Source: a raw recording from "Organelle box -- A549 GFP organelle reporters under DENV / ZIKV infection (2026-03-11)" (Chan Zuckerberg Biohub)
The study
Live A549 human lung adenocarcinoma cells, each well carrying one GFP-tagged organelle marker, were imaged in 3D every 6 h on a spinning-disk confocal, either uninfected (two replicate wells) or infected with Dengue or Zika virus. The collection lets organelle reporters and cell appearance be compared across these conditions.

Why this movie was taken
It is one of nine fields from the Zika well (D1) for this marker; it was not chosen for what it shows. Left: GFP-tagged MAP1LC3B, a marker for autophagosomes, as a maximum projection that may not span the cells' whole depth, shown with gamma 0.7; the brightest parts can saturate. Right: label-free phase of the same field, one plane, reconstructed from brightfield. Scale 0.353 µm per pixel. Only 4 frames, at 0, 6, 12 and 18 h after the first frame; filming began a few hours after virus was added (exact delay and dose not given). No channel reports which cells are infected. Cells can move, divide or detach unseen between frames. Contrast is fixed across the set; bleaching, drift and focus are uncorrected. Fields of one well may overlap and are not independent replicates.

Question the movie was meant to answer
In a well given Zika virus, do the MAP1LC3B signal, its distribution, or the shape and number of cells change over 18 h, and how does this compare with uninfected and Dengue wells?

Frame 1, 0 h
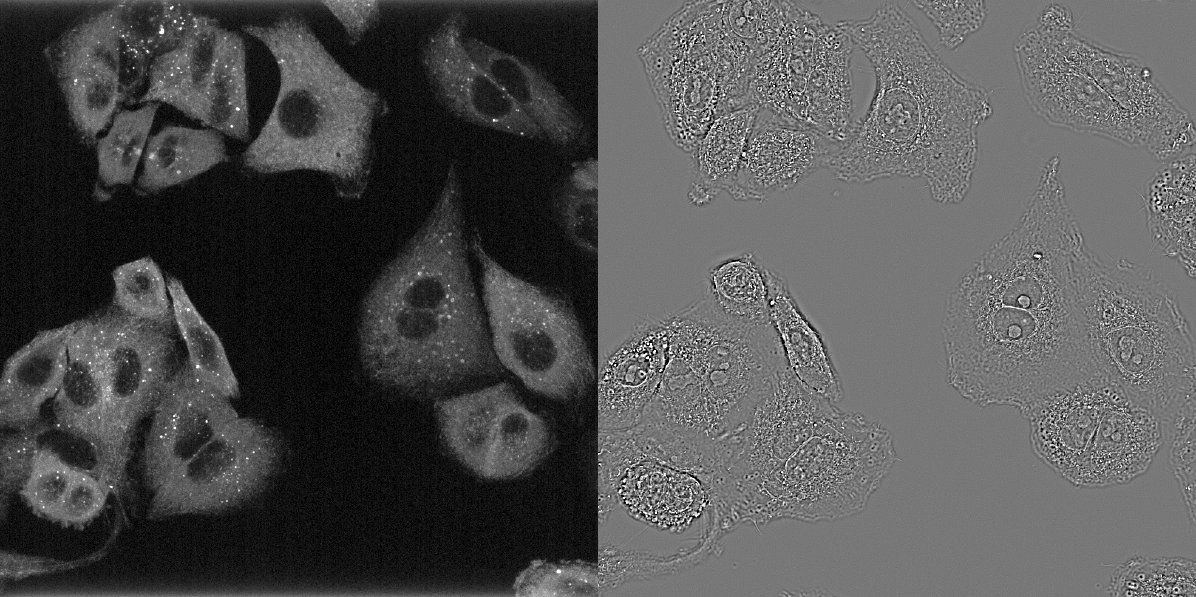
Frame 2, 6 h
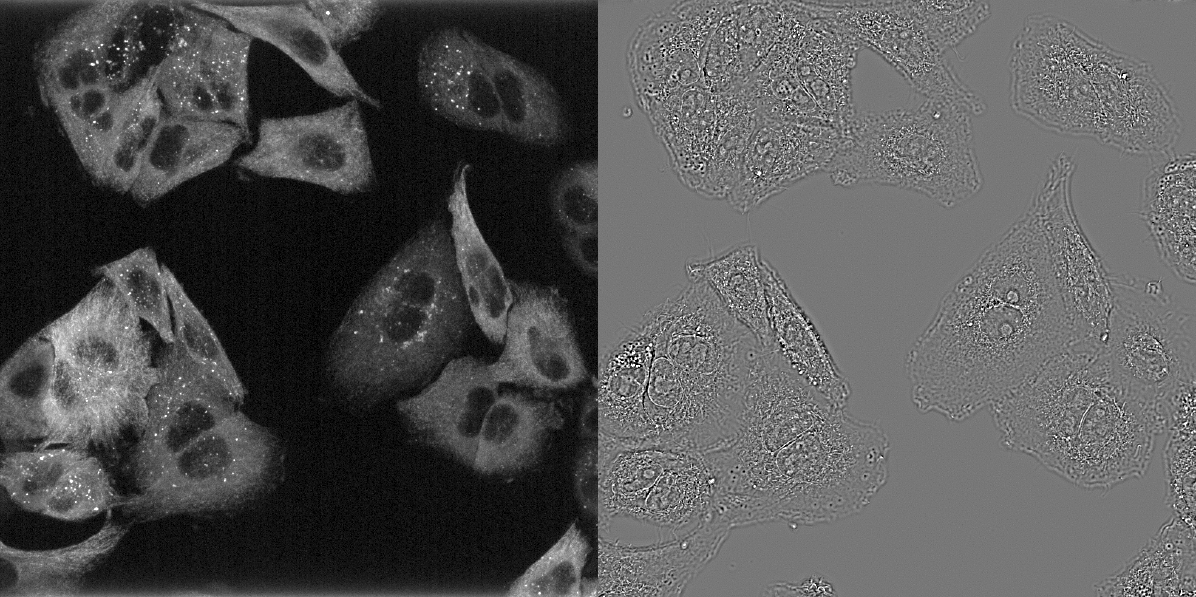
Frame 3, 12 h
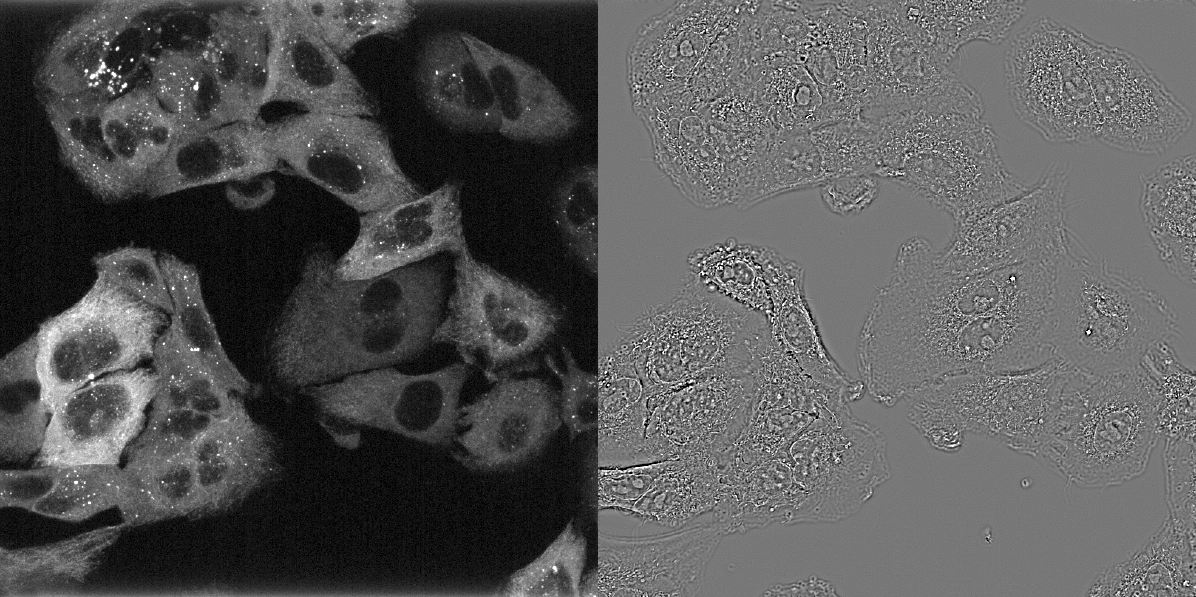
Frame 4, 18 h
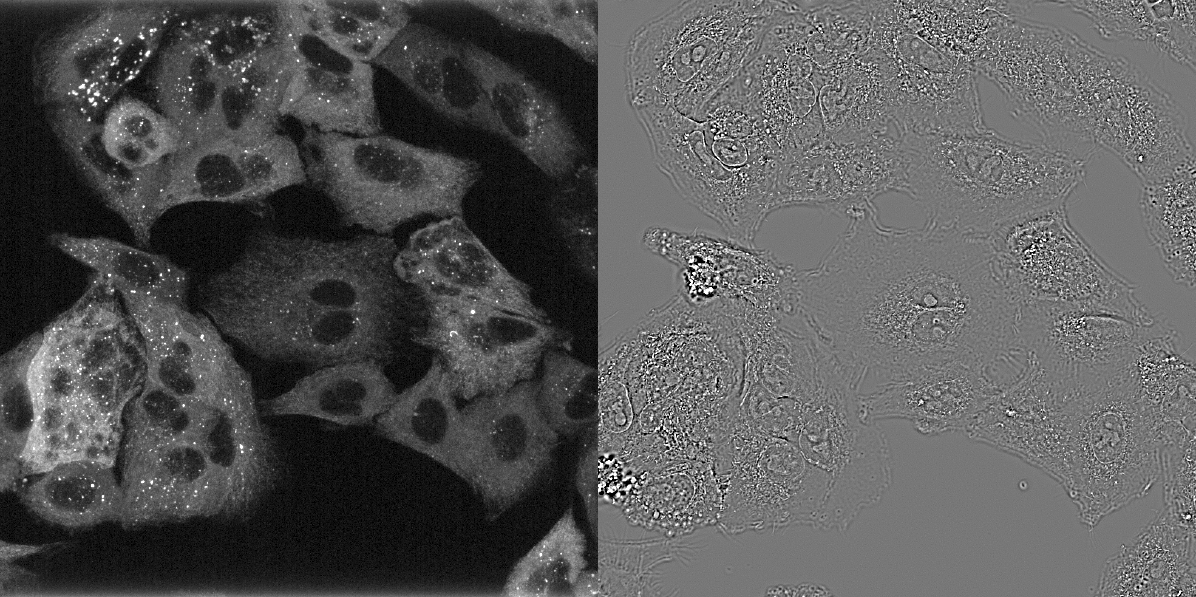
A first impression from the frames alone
A binucleate cell seems to become two cells, then a single pocketed mesh within 6 h. The frames show one bright two-nucleus area at 6 h and two bright bodies at 12 h, each with one large nucleus and a clear cleft between them. At 18 h the cleft is gone and the same place holds a coarse LC3B mesh with many puncta and dark pockets. If both bodies are the same cells throughout, the separation was reversed. This could be regressed cytokinesis, cell-cell fusion, or a second abnormal division giving lobed nuclei. Alternatively, the cells may be vacuolating: Zika causes ER-derived vacuoles in other cell types, and displaced cytoplasm would look like a mesh. Simple overlap is also possible. The sequence is the strongest change of state in the field.

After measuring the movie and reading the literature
A half-split bright cell becomes a pocketed cell
In one cell of one movie, a bright area with two nuclei looked half split in two at 12 h, and six hours later the split was gone and the same place held a mesh with about nine dark pockets; a failed division is the likeliest cause, but no stain or depth image tested it.

What decides this case was not available: z planes, a nuclear stain, short intervals and an infection stain. The sequence is seen; its cause is untested, and it is 1 cell in 1 of 6 movies.

In the lower-left island a bright LC3B territory has two nuclei at 6 h, appears as two bright bodies with one large nucleus each at 12 h, and at 18 h is a coarse mesh without a clear cleft.

The first correction is that the two bodies were not shown to be two separate cells. The cleft runs in from the right and is deep (0.13-0.53 of its flanks), but on the left a strip about 5 µm wide stays at 0.93-0.94, and any left-to-right path crosses 0.98 of cytoplasm level. The projection could itself have made that strip by overlap, and could equally hide a membrane at 18 h. The seam test was not checked on a known cell border, so it cannot prove a single cell. 

At 18 h nine dark pockets are found, against two at 6 h and three at 12 h, one of those merged with the cleft. A few touch the outline. Puncta did not rise between 12 and 18 h (203 and 189).

My best reading is failed division of a binucleate or polyploid cell (about 45%, inferred). A neighbour in the same island appears to go from two nuclei to four or more lobes. Lobed or multinucleate-looking cells occur in all 5 other movies, including both uninfected wells, though I did not count them. Against it: no mitotic figure was caught, simple regression should leave two big nuclei, and summed signal rose 43% then fell 29%, which could mean that different cells were included.

Infected-cell remodelling (about 25%) and overlap (about 25%) remain. The large GFP-poor area is granular in phase, and similar domes, picked by eye, are in both other Zika fields. Zika gathers ER into large perinuclear compartments and causes vacuoles in other cell types. A field-wide pocket count showed no Zika excess but failed its own positive control, so specificity is open.

There is no source paper. The nearest paper opened reports regression hours into cytokinesis, giving multinucleate cells, after chrysotile; abnormal mitosis with micronuclei is reported in Zika-infected neural progenitors. What is left is a single unlabelled case of a known kind, useful only as a pointer to the archive's 3D stacks and virtual nuclear stain.

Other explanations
1. Infected-cell remodelling or vacuolation (about 25%). For: Zika well; the large GFP-poor area at 18 h is coarse and granular in phase, and somewhat similar domes appear in ZIKV_2 and ZIKV_8 at 18 h (2 of 2 other Zika fields, picked by eye); Zika makes perinuclear ER compartments of 50-300 µm² and ER vacuoles in HeLa cells, fibroblasts and astrocytes. Against: no infection readout; no blind count in controls; it does not itself explain the lost cleft.
2. Overlap in projection (about 25%): two cells stay separate and slide over each other, or a neighbour's sheet and nucleus cover the upper right. For: ridges and granular phase there; a maximum projection can hide a stacked membrane and can also make a false cytoplasmic strip at 12 h; signal sum and area are not conserved. Against: the bright left rim is continuous and pockets lie in the lower half too.
3. True cell-cell fusion (about 5%). For: cleft lost. Against: the bodies already looked joined at 12 h, so no fusion is needed; fusion was not clearly seen elsewhere.
Global contrast, drift or saturation artefact: unlikely, since neighbours keep their look in the same frames.

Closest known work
Nearest: PMC4891019 (opened, passages). Same: daughters joined by a bridge regress into one multinucleate cell after 4-16 h, and multinucleate cells divide abnormally with daughters re-fusing. Differs: chrysotile fibres, RPE-1 and LC-HK2 cells, time-lapse that follows the event. What is left as new is only one unlabelled A549 cell in a Zika well with many small pockets, cause unknown.
PMC5180086 (opened, passages): abnormal mitosis, micronuclei and multipolar spindles in Zika-infected neural progenitors by live imaging against mock; no regression in the passages read.
PMC10754076 (opened, passages): Zika gathers ER into perinuclear compartments, 16-28 hpi; HeLa, ER label, no division in the passages read.
PMC9555206 (opened, passages): Zika vacuoles in neural progenitors and, cited, other cell types; electron microscopy, rising to 72 h.
PMC6199859 (opened, passages): polynucleated giant A549 cells in staurosporine-treated but not untreated cultures.
PMC5355243, PMC6721694, PMC9957731 (abstracts only): divisions of binucleate cells, polyploidy by cytokinesis failure or cell fusion, and nuclear fragmentation in giant cancer cells.

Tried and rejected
Automatic count of small dark pockets over whole fields: densities were similar in all wells (0.6-1.6 per 1000 µm²), which gives no support for a Zika excess, but the detector missed most pockets visible in the target cell, so it is not a valid negative. Minimum-cost seam path: ran round the outside of the cell at 6 and 18 h; discarded and replaced by a bottleneck test inside the outline, which itself lacks a positive control on a known cell border. Hand-outlined comparison cells were chosen by eye and some outlines include neighbours' edges, so their counts only illustrate. Puncta increase from 12 to 18 h: not found (203 then 189).

